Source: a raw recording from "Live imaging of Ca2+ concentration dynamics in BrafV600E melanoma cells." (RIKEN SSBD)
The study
The authors ask what triggers Ca2+ transients in mouse tumour cells, used as a proxy for prostaglandin E2 secretion, with intravital imaging, cultured cells and whole-mouse bioluminescence.

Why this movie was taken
It is one of a series on cultured parental or Tbxa2r-knockout BrafV600E mouse melanoma cells, six dishes, each filmed for 3 min per step as medium and then thromboxane receptor agonists were added. Here: parental cells, serum-starved, 1 µM U46619 (agonist). The drug is inferred from the file name; the archive lists I-BOP. Addition time is not recorded (inferred: around the start). Inferred earlier steps in this dish: medium 22 min before, 10 nM I-BOP 18 min, 100 nM I-BOP 14 min, 100 nM U46619 7 min; no washout recorded. Wide-field, 40x. Left: GCaMP6s in grey (brighter when cytosolic Ca2+ rises), fixed contrast, gamma 0.7. Right: dF/F of the same field, black (0) through red and yellow to white (1 or more); F is each pixel's 20th percentile over the movie, and field-wide changes were subtracted. Movement and focus shifts also appear in dF/F; a rise lasting the whole movie does not. 19 frames, about 10 s apart (4 s exposure), 0 to 181 s; 0.568 µm per pixel; binned 5 x 5, lightly smoothed.

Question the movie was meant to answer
Does cytosolic Ca2+ change in parental melanoma cells given this agonist, and if so in which cells and when?

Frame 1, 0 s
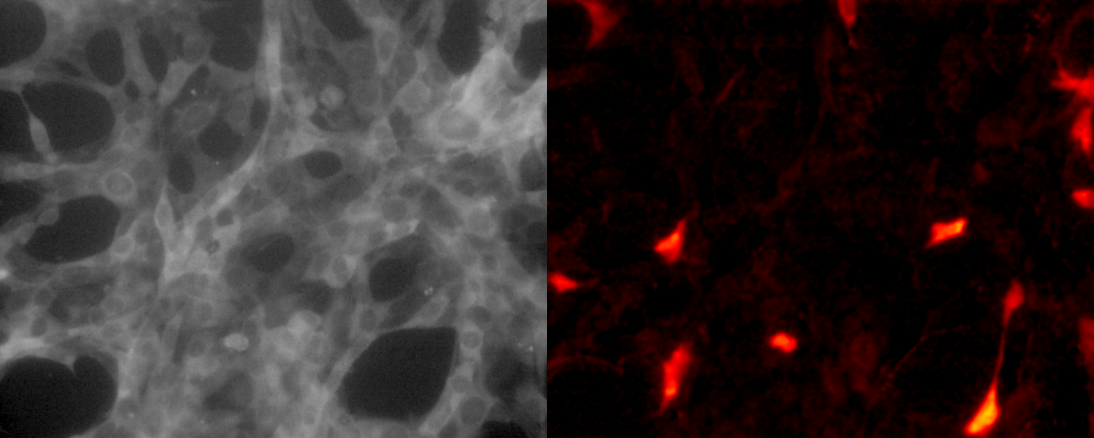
These BRAF V600E mouse melanoma cells form a crowded, partly overlapping sheet with cell-free gaps, some of them crossed or bordered by thin processes. GCaMP6s fills the cytoplasm and leaves many nuclei as dimmer discs, so the signal mainly reports cytosolic Ca2+. U46619 is a stable thromboxane A2 mimic. In other cells its receptor, TP (encoded by Tbxa2r), couples largely through Gq to phospholipase C, whose product IP3 releases Ca2+ from the ER; store-operated entry can prolong the rise, and pumps end it. High Ca2+ can activate cytosolic phospholipase A2, freeing arachidonic acid for prostaglandin E2 synthesis, which is why Ca2+ serves as a proxy here. The test is whether 1 µM agonist drives this pathway, and in which cells.

At the outset, about a dozen cells or cell parts already have raised Ca2+, while most of the sheet is near its own baseline. The active cells are mostly scattered, with several close together at one edge, and one signal runs along a thin process joining two swellings, probably a single elongated cell. This is more activity than the same line shows in two drug-free recordings of other fields, where at most about six sites are raised at once. An early response to this dose is therefore plausible. Activity left over from earlier agonist doses would look the same, and prior exposure may have desensitised receptors in the silent cells.

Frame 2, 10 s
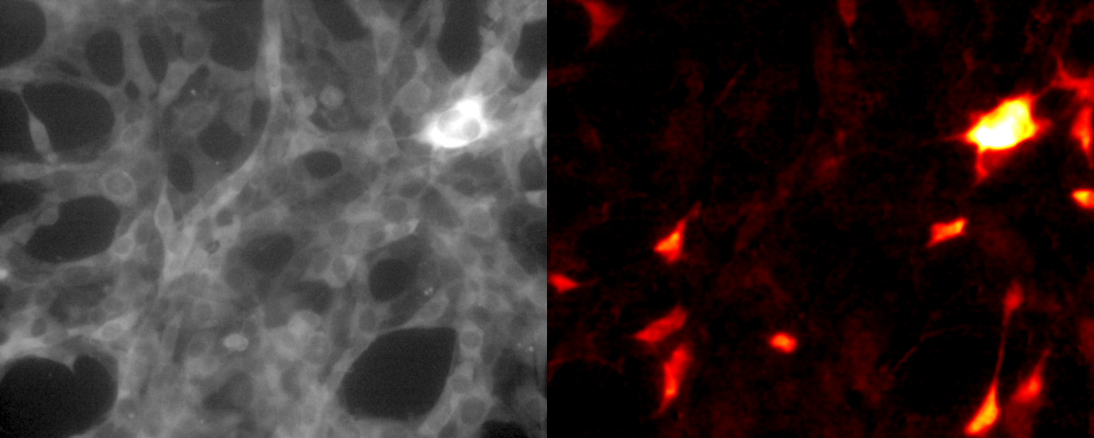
One large, spread cell fires a strong Ca2+ transient, going from near its own baseline to at least double its resting GCaMP6s signal within one 10 s interval. The rise fills the cell body and reaches into its short processes, as expected if IP3 receptors release ER Ca2+ throughout the cell, although entry across the plasma membrane could look the same at this sampling rate. Most surrounding cells stay quiet, so there is no sign yet of a wave passing to them. The weaker lobe beneath it may be its own process, an overlapping cell or out-of-focus glow.

Two other cells switch on more modestly, each beside a cell already active, which could be coupling or chance, and two cells at the field's edge near the large responder strengthen further. Another active cell at the edge fades, while most of the others hold their raised Ca2+, so their elevations outlast 10 s. The area of sheet with clearly raised Ca2+ therefore doubles, from under 2% to almost 4%. Each cell starts at its own time, but Gq-driven release often begins after a different delay in each cell, so staggered onsets are compatible with TP activation as well as with spontaneous activity.

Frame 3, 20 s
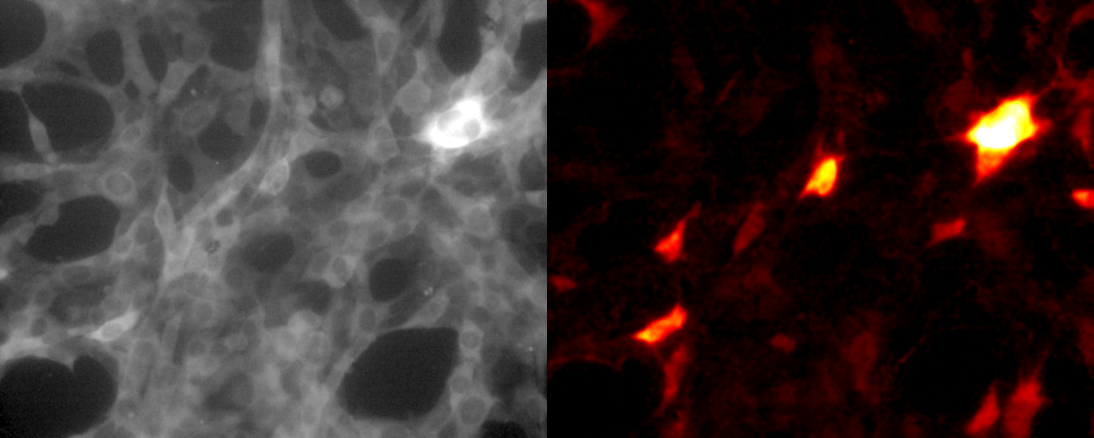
The melanoma cells are now ending more Ca2+ transients than they start. About a dozen raised sites lose signal in this interval, while only a few gain. A cell in the middle of the sheet, almost at baseline 10 s ago, jumps to more than one and a half times its resting GCaMP6s signal, while an elongated cell a little way off rises only weakly. Two neighbours near a gap diverge, one strengthening as the other fades. That argues against a shared focus shift and against tight coupling between them, weakening the idea that adjacent firing reflects spread.

Recovery is also fast in some cells: a small rounded cell loses most of its signal within 10 s, probably as SERCA and plasma-membrane pumps clear Ca2+ once release slows. In the elongated cell active from the start, the thin process and its far swelling fall along with the cell body, supporting a single cell. The large cell stays strongly elevated, perhaps through continued release or store-operated entry. Many recoveries falling in the same interval could mean that a cluster of responses began close together, before or around the first frame.

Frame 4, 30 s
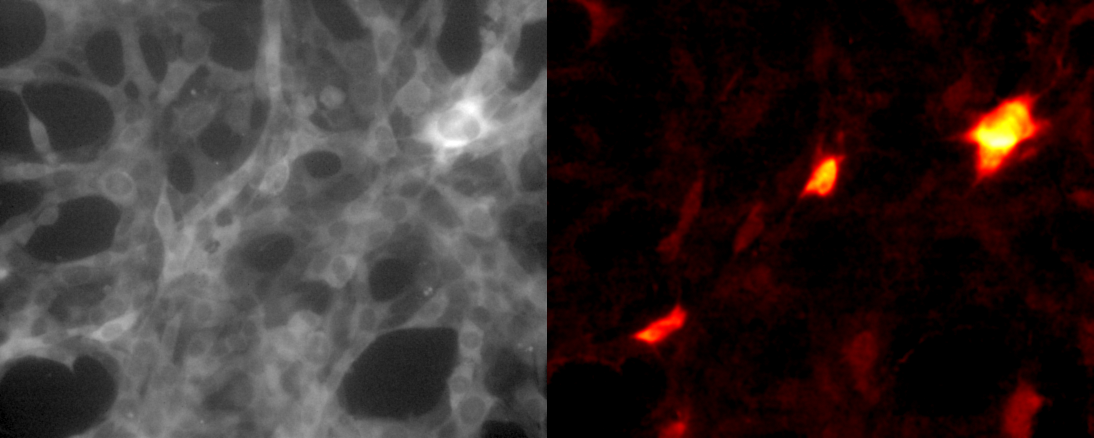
The sheet is now quieting, with many more melanoma cells ending Ca2+ transients than starting them. A small cell below the large responder, one at the field's edge and one of a neighbouring pair near the bottom drop to or near baseline within 10 s, while the other member of that pair stays raised. An elongated cell on the opposite side loses most of its signal too. Only two small rises go the other way: one at the lower edge, already building at 20 s, and the start of one in a spindle-shaped cell. Whatever set off the early firing is recruiting few further cells.

The large cell has begun to recover, but slowly, so clearance is probably still opposed by continued release or entry. Its lower lobe holds its signal as the main body dims. That makes simple out-of-focus glow unlikely and favours an overlapping cell or a process with delayed Ca2+. The mid-sheet cell that fired at 20 s stays high, so transient length differs between cells, probably reflecting differences in IP3 production, store content or pumping.

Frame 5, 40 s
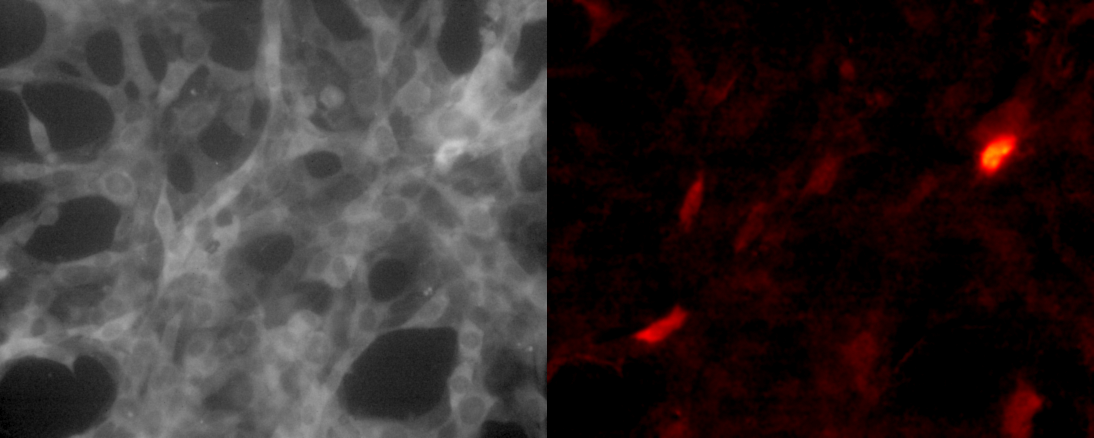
The large responder has ended its Ca2+ transient abruptly: its cell body drops from well above rest to near baseline within 10 s, after about 30 s of elevation. Release or entry has probably fallen below the rate at which pumps clear Ca2+, so the slow decline at 30 s was the start of recovery. What stays high is a compact, cell-sized body where the lower lobe was, reaching into the part that was brightest at 30 s. This favours a smaller, overlapping cell with its own timing, whose signal added to the large cell's. When the same large cell fired at 10 nM I-BOP in an earlier recording, no such body outlasted it, which makes a slowly clearing region of the large cell less likely.

The mid-sheet cell also falls almost to baseline, so its transient lasted roughly 20 s. The spindle-shaped cell strengthens modestly, while cells near two lower gaps remain raised. The small rise at the lower edge has halved. Activity is now sparse, as most of the early transients have run down.

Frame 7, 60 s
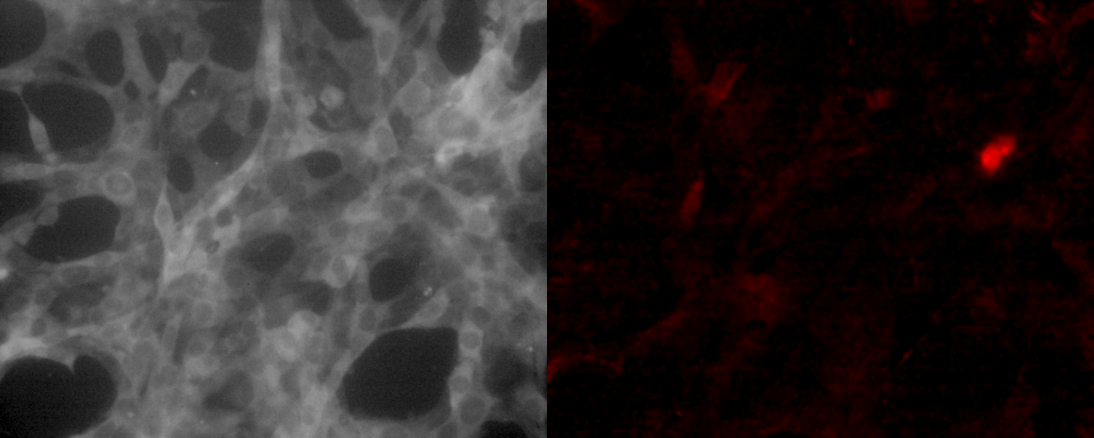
The sheet has moved into a quiet phase, with almost every remaining Ca2+ transient ending and no strong new one starting. The cell beside the lower gap loses most of its signal within 10 s, and the one near the bottom edge takes about 20 s. The spindle-shaped cell holds until 50 s, then fades. These staggered recoveries suggest that each cell ends its own release or entry, rather than all losing a shared stimulus.

The compact body beside the large responder declines steadily but stays well raised, its outline unchanged while the larger cell rests. That strengthens the case for a separate cell, probably with slower clearance or lingering IP3-driven release or entry. A branched cell and a few others rise only faintly.

If 1 µM U46619 is already present, it is not sustaining widespread transients. A brief response that has already run its course would fit, as Gq-driven Ca2+ release is often short-lived even while agonist remains. Late arrival, receptor desensitisation by earlier doses or weak TP coupling would also fit, and a steady movie-long rise would be missed.

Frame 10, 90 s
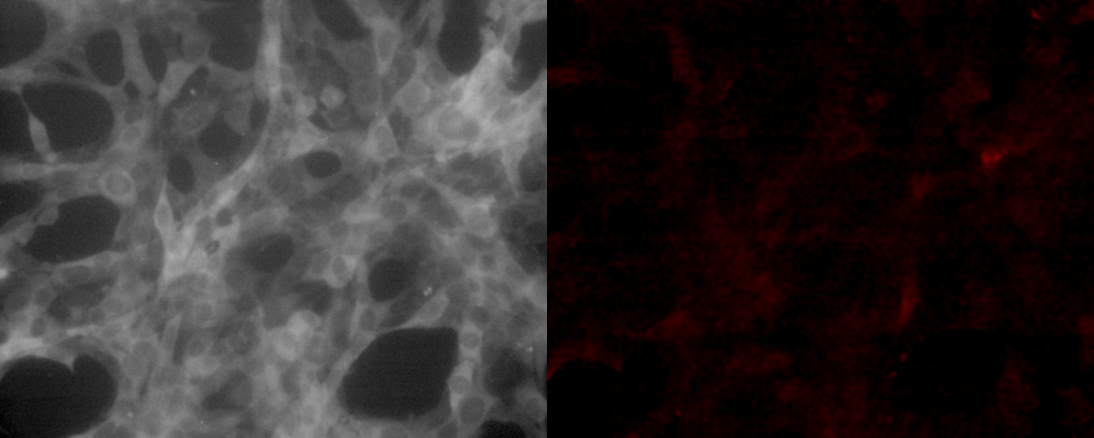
The sheet reaches its quietest state so far, with the last strong Ca2+ transient running down and almost no cells replacing it. The compact cell beside the resting large responder loses signal at each step, quickly at first and then more slowly, leaving a small, weak remnant by 90 s. A smooth decay lasting tens of seconds is too slow to be set by GCaMP6s unbinding alone. Release or entry is probably tapering off while pumps clear the Ca2+, although weak pumping could look the same. The spindle-shaped cell and the branched cell also fade towards baseline.

The only clear newcomer is a narrow cell beside the large lower gap, which rises weakly at 90 s, perhaps the start of a transient. Other faint patches are too close to background to call responses.

Half the recording has now passed, with the firing concentrated in its first 40 s. If the agonist was on the cells from the start, its effect was a short burst in a minority of cells, and receptor desensitisation or store depletion could be holding the rest of the sheet quiet. Late addition remains possible.

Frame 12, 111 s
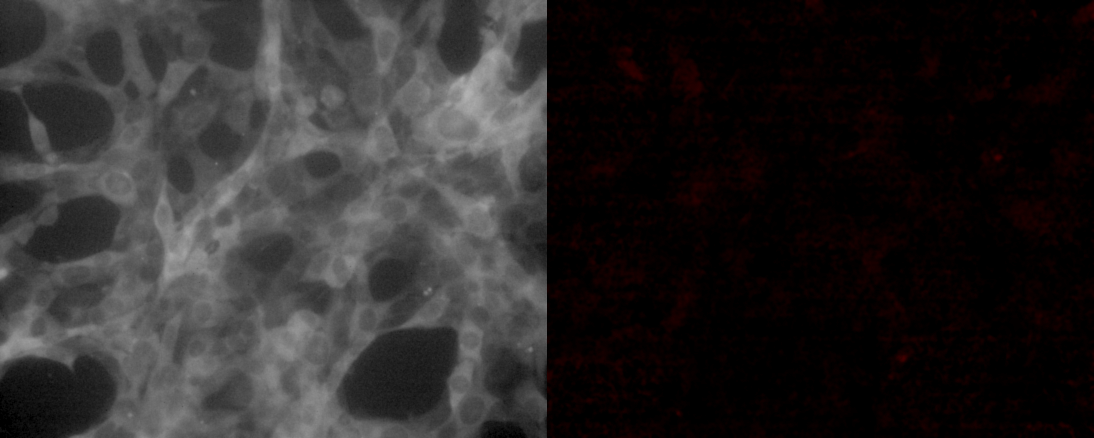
Nearly every melanoma cell now rests close to its own baseline, so release and entry are balanced by pumping at low cytosolic Ca2+. The compact cell finishes its long recovery, its remnant weakening at 101 s and shrinking to a trace by 111 s, roughly a minute after the large neighbour came to rest. Neither cell fires again, so there is no sign of the repetitive oscillations that sustained IP3 production drives in many other cells.

The narrow cell beside the large lower gap is almost back to baseline at 101 s. Its 90 s rise was therefore not the start of a lasting transient. Faint signal across much of the sheet vanished in the same step, so a slight focus or brightness shift may have contributed. Two weak signals persist in thin cell strands between the upper gaps, too faint to separate from small movements.

Such quiet suggests little Ca2+ drive for prostaglandin E2 synthesis, but a steady movie-long elevation would be hidden.

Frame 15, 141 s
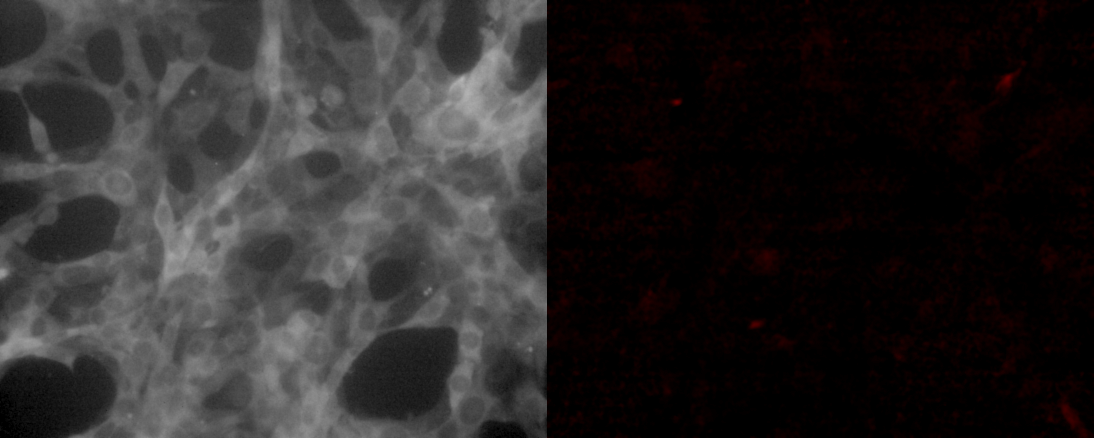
The sheet stays near rest, with only a few weak, local rises and no agonist-wide response. A tapered cell or process beside an upper gap, in the densest part of the sheet, brightens from 121 s and strengthens slightly by 141 s. It keeps its outline, and the signal stays far below that of the early large responder, which rose within 10 s. This could be slow, low-level Ca2+ release or entry. Slow cell movement is also plausible, especially as an elongated signal strengthening over the same period in a lower corner also borders a gap.

A spot smaller than a cell body persists in the lower middle of the sheet from 121 s, perhaps a process or a moving particle. Other faint streaks last only one or two frames and are not clear events.

The compact cell's last trace disappears by 131 s without refiring. Delayed recruitment by U46619 now looks less likely, unless it was added very late.

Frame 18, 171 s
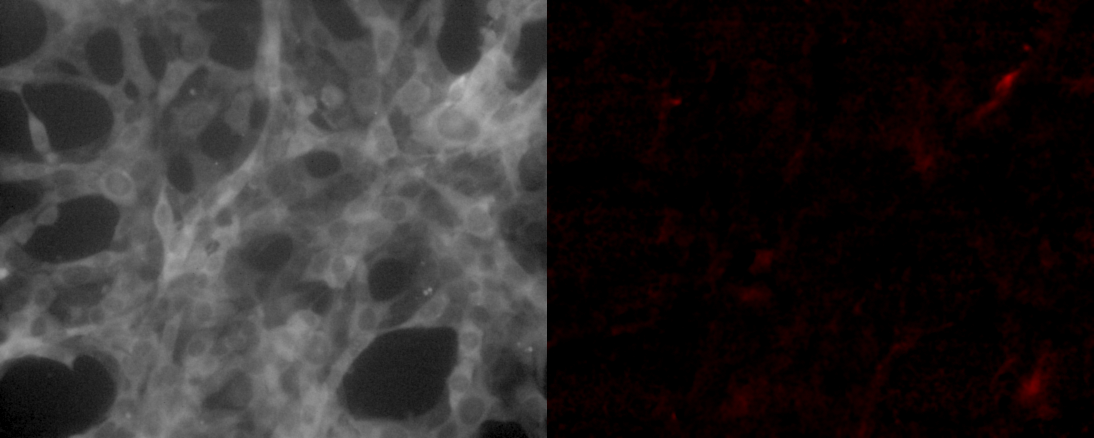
A cell beside the large lower gap fires again, about two and a half minutes after its first Ca2+ transient, while the sheet as a whole stays quiet. At rest at 141 s, it brightens by 151 s, peaks at 161 s with signal reaching into a thin process, then weakens by 171 s. The rise occupies the same part of the cell, and the same process, that lit up at 10 s, but reaches only about half the strength. This return to the same site favours a second, weaker round of Ca2+ release or entry over a cell edge shifting across the gap. Partly refilled stores or fewer responsive receptors could both make it smaller.

The tapered cell by the upper gap also strengthens, its signal lengthening along the cell until 161 s before easing slightly. Ca2+ spreading along it is possible, but slow movement remains equally plausible. The lower-corner signal is almost gone by 161 s.

The two active sites are far apart with quiet cells between them, giving no sign of a travelling wave. Late, sparse firing like this could be spontaneous or a slow repeat under lingering agonist, and this recording alone cannot separate them.

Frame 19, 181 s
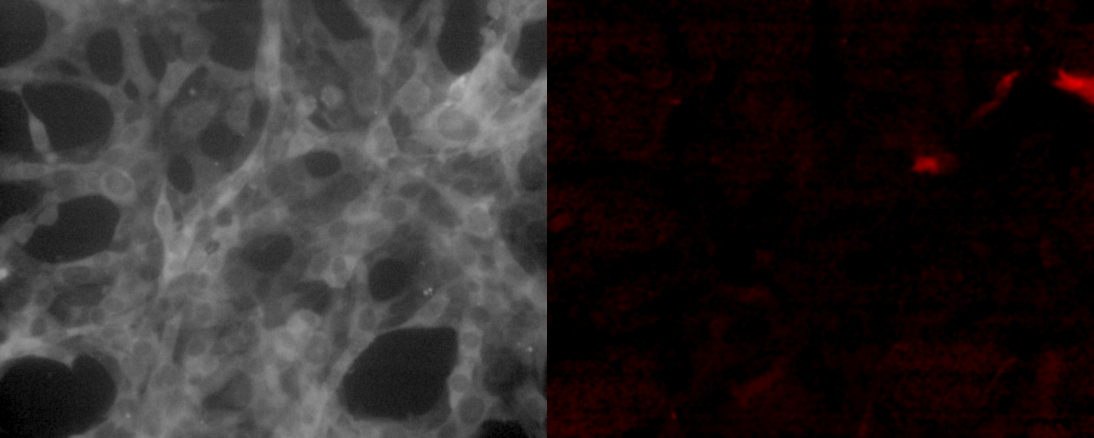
Two sites in the dense part of the sheet now show new rises, probably the start of Ca2+ transients, just as the recording ends. One, cut off by the field's edge, goes from almost nothing to a clear but moderate GCaMP6s rise within 10 s, across a broad area and into a short pointed end. It fills the same outline that was active from 0 to 20 s, so this is probably the same cell firing a second time. The other brightens in a compact patch, smaller than most cell bodies, where only a faint haze lay at 171 s. The field dims slightly in this step, so with one frame refocusing cannot be excluded for the patch, but it is an unlikely cause of the edge cell's matching outline.

The tapered cell between them eases only slightly, while the cell by the large lower gap returns almost to baseline, completing its weak second rise. Most of the sheet remains quiet. Over three minutes, firing was staggered and mostly early, with late repeats in two of the early cells. An early burst followed by sparse repeats fits a short agonist response in a responsive minority, but the unknown addition time and the earlier doses leave the cause unproven.

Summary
These BRAF V600E melanoma cells hold cytosolic Ca2+ low by pumping, and GCaMP6s brightens when release from stores or entry outpaces clearance. In other cells, the TP receptor that U46619 activates drives release through Gq, phospholipase C and IP3. High Ca2+ can then promote prostaglandin E2 synthesis, as single-cell Ca2+ transients do in MDCK epithelium [PMC10945702].

At 0 s, about a dozen scattered cells or cell parts already had raised Ca2+. One large cell at least doubled its signal by 10 s, stayed high to 30 s and was near baseline by 40 s. A mid-sheet cell was strongly raised at 20 and 30 s, then fell. Activity was greatest at 10 to 20 s, and most sites had recovered by 40 s.

By 60 s only a compact cell beside the large responder remained clearly raised. It declined slowly, disappearing by 131 s. The sheet was then nearly quiet, apart from weak, ambiguous rises from 121 s. Two early sites fired again, one at 151 to 171 s and one at 181 s. No sheet-wide burst or travelling wave appeared.

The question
The movie answers this partly. Cytosolic Ca2+ clearly changes in a scattered minority of parental cells, mostly in the first 40 s: about a dozen sites at 0 s, the large cell from 10 to 30 s, and the mid-sheet cell at 20 and 30 s. The 60 and 141 s frames show the return to quiet, and 151 to 181 s show sparse repeats.

Comparison with other recordings favours an evoked early burst. Clearly raised Ca2+ covers up to 3.7% of the field here, against 0.7% or less in two drug-free recordings of other fields. In this same field, 500 nM I-BOP 11 min later again opened with a burst in many of the same cells, the mid-sheet cell firing once more at 20 and 30 s, whereas 10 nM I-BOP had raised only two or three sites at a time. Earlier doses had therefore not silenced these cells.

This does not prove action through TP. The addition time is unknown, some cells were active in the first frame, fluid addition can itself stimulate cells, and earlier agonist may linger. A steady movie-long rise would be hidden. A vehicle addition in the same field and the Tbxa2r-knockout recordings are needed.

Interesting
1. Two early responders fire again: a cell cut off by the side edge, beyond the large responder, at 0 to 20 s and 181 s, and a cell beside the large lower gap at 10 s and about 161 s, more weakly. The edge site also repeats about every 80 to 90 s under 500 nM I-BOP. Slow IP3-driven repeats are one possibility. Confidence is moderate. Longer recordings with single-cell tracking and a vehicle control would test this.

2. The large responder recovers abruptly, while the compact body overlapping it stays raised for tens of seconds longer. They are probably two cells, because at 10 nM I-BOP the large cell fired and no compact body outlasted it. Different agonist sensitivity and slower clearance could explain the difference. That large-cell transient also makes simple triggering of one by the other less likely. Confidence is moderate to high for separate cells. Confocal imaging with a membrane marker, then apyrase or gap-junction block, would test both points.

3. At 0 s a thin process and the swellings at both its ends share raised Ca2+, which had fallen together by 20 s. The same outline lights up together at 10 nM I-BOP and 500 nM I-BOP. One elongated cell is likely, but a bridge coupling two cells is possible. Nuclear labelling, photobleaching recovery and faster imaging could decide.

